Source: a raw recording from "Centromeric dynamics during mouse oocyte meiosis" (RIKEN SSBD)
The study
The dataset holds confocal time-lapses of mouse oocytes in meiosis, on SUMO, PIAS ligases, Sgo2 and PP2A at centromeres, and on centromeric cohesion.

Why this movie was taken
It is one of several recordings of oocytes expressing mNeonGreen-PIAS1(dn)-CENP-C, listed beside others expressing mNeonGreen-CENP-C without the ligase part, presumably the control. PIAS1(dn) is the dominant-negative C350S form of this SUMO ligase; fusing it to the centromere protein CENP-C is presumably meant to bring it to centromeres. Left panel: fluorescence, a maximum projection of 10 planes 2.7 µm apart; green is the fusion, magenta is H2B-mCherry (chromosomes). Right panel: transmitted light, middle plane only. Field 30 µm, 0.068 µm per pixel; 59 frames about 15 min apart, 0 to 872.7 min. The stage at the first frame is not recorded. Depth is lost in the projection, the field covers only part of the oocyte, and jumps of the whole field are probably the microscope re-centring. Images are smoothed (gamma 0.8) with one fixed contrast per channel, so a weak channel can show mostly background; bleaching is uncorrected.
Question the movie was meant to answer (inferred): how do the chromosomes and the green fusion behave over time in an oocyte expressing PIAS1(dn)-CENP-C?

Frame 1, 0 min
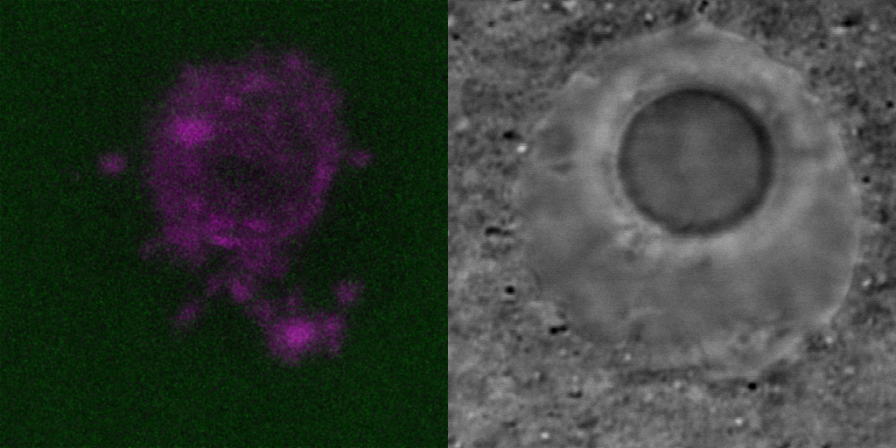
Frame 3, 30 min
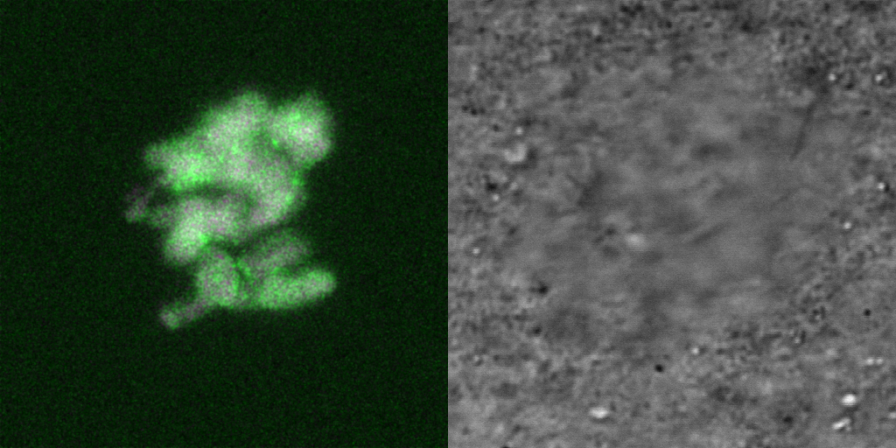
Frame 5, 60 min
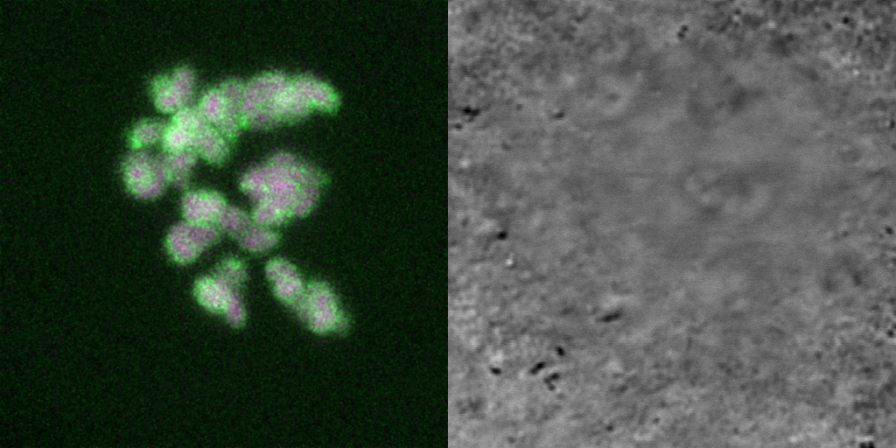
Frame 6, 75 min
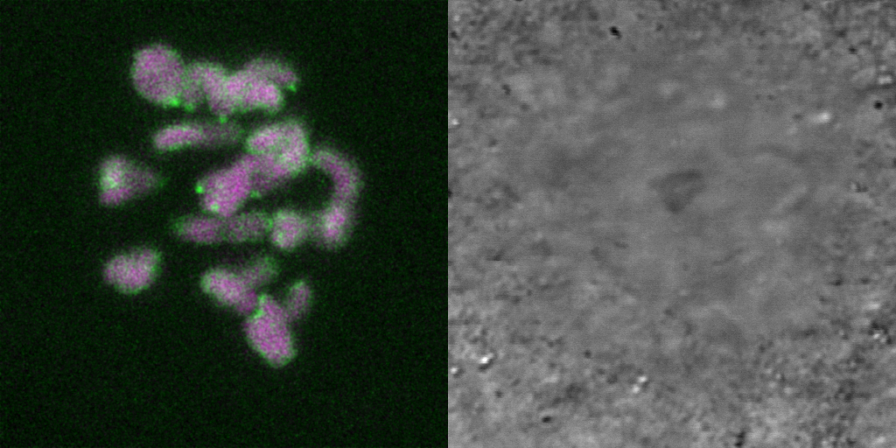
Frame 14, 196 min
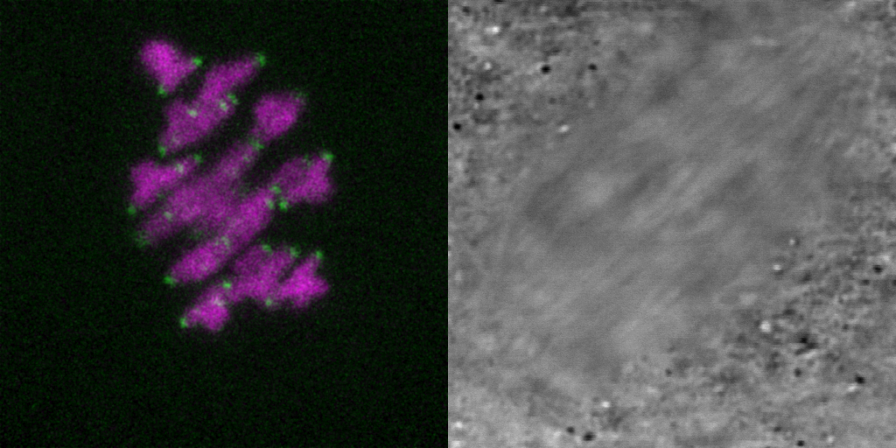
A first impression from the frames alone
The fusion floods whole chromosomes, then leaves the arms within about an hour while foci persist. Seen: at 15 min the fusion is around the chromatin but not on it; by 30-45 min it strongly coats nearly all chromatin; by 75 min the coat has lost more than half while foci stand out without dimming, and by 120-196 min foci dominate. The lag between envelope opening and visible binding, then selective unloading, suggests two timed switches and not diffusion plus bleaching. Inference: rising CDK1 activity could raise CENP-C's affinity for centromeric nucleosomes, or something could evict it from arms. CENP-C alone also coats briefly, so this may be an unreported property of excess CENP-C. It also means the dominant-negative ligase briefly acts on arms.

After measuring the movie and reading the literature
Injected CENP-C briefly coats whole oocyte chromosomes
In six of six filmed mouse egg cells, injected centromere protein CENP-C, with or without an attached ligase, covered whole chromosomes as the nucleus broke open, then mostly left the arms over a few hours while staying at the centromeres.

What cannot be tested here comes first: cause. There is no photobleaching, dose series, endogenous tag, kinase or condensation perturbation, and no movie without CENP-C.

CENP-C normally marks centromeres. In this oocyte the PIAS1(dn)-CENP-C fusion is shut out of the nucleus, is evenly mixed at 15 min, and by 30-45 min covers the chromatin. Arm signal above cytoplasm is 0, 503, 667 in frames 2-4, then 289 at 75 min and 54 at 195 min, while H2B is level after frame 4 and foci stay at 238-301 over frames 6-14. The first reader's observation is confirmed, with two limits: foci can be judged only from about 75 min, and they fall later (168 at frame 24).

The coat occurs in six of six oocytes, three with the ligase part and three with CENP-C alone. From 40-45 to 240 min after the peak, arms lost 60-87% and foci lost less in six of six; ligase-movie foci still lost 24-43%.

The interpretation is partly supported. The lag in L27 is one frame without coat or visible foci, and may mean that the envelope had just opened. Better evidence is the controls: in three of three, CENP-C was already in the intact nucleus, and arm signal over nucleoplasm then rose at least about ninefold, against a 2-3 fold rise of H2B. Against an all-or-none switch, two of the three already had a small arm excess. CDK1 and condensation are candidates only.

Unloading is partly falling supply. The arm-to-far-cytoplasm ratio falls in six of six, but control cytoplasm is near the black level, and sampling nearer the chromosomes made L20's ratio roughly flat for about 2 h.

Unplanned: arms cleared faster in three oocytes with PIAS1(dn) (26-33 min) than in three without (46-67 min; p = 0.1, post hoc). Nuclear entry and load differ too, so this is only a lead. Location on arms is seen; ligase action there is untested.

Could processing make this? Maximum projection, smoothing, gamma and clipping distort size: overlap raises coat values, and clipping lowers L27's peak. They should act similarly on H2B, which does not follow the fall in L27, and integrated green/H2B falls in six of six. Sparse 15-20 min sampling could miss the true peak. Projection can place cytoplasm over the nucleus. None of these makes the coat itself.

Nearest opened paper: PMC13679647, same mNeonGreen-CENP-C approach in mouse oocytes, with no coat in the passages read. The source paper was not available, so newness is provisional. The likely use is a caution about injected CENP-C as a centromere anchor.

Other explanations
1. Access plus shrinking supply (25%): for, free green falls in all 3 ligase movies after breakdown, and their fusion was outside the nucleus before it. Against, 3 of 3 controls had nuclear CENP-C before the coat. Arm/far-cytoplasm ratio falls in 6 of 6 (L27 9.3 to 1.7, L22 15.3 to 3.0, L12 10.6 to 3.4, L15 32 to 3.9, L20 27.5 to 9.6, L17 37 to 6.8). Measurement going the other way: with cytoplasm taken near the chromosomes, L20's ratio stayed about 15-23 from frame 6 to 15. Control cytoplasm values (5-14) are close to the unknown black level, so control ratios are weak evidence.
2. Bleaching as main cause (<5%): arms and foci do not fade together; H2B steady in L27. Not directly tested.
3. Compaction, projection or display (<5%): see full report.
4. PIAS1 part alone (<5%): CENP-C alone coats in 3 of 3. It may change size and timing.
5. Overexpression as a necessary condition (about 60%, compatible with the best explanation): untested.

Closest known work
Nearest opened: PMC13679647 (selected passages), mNeonGreen-CENP-C from injected mRNA in mouse oocytes. Same: probe and cell type. It reports kinetochore localisation and no alignment or segregation defects from CENP-C overexpression. Different: the passages read mention no arm coat; its figures and videos were not seen. Left as new: the transient coat and its timing around breakdown.
PMC10721191 (opened, passages): in fly oocytes, overexpressed CID (CENP-A) spreads over chromatin and brings CENP-C. Different: needs ectopic CENP-A; no brief coat described.
PMC4236741 (opened, passages): CENP-C fragment binds CENP-A/H3.3 nucleosomes in vitro; no timing.
PMC5472775 (opened, passages): CENP-C nucleosome-binding domains in human cells; no coat in the passages.
PMC8714079 (abstract only): CDK1 and KNL-2 in worms.
Recalled papers on CDK1 control of CENP-C and CENP-C on H3 nucleosomes could not be opened; leads only.

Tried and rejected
Coat returning at anaphase: arm/H2B rises for a frame or two (L27 0.11 to 0.21; L22 0.12 to 0.24) but chromosomes crowd and foci overlap; not claimed.
Entry-to-binding lag in L27: one frame, not timed.
Focus values under the coat (L27 frames 3-5): contaminated.
'L20 arms do not exceed nucleoplasm' generalised to all controls: rejected, since L17 and L15 show a small excess.
'L20 supply ratio flat': depends on where cytoplasm is sampled (a check against 36).
Absolute half-times: depend on gamma and plateau; group order held for half q, plateau-subtracted half q and unnormalised half arm with both gamma settings (unnormalised 26-42 against 56-89 min at gamma 1.25; 29-52 against 83-108 at 1.0).
Integrated green/H2B includes foci, so its slower control fall (70-74% left at 45 min against 37-51%) is biased and not used for the group comparison.
Intensities are not comparable between movies.

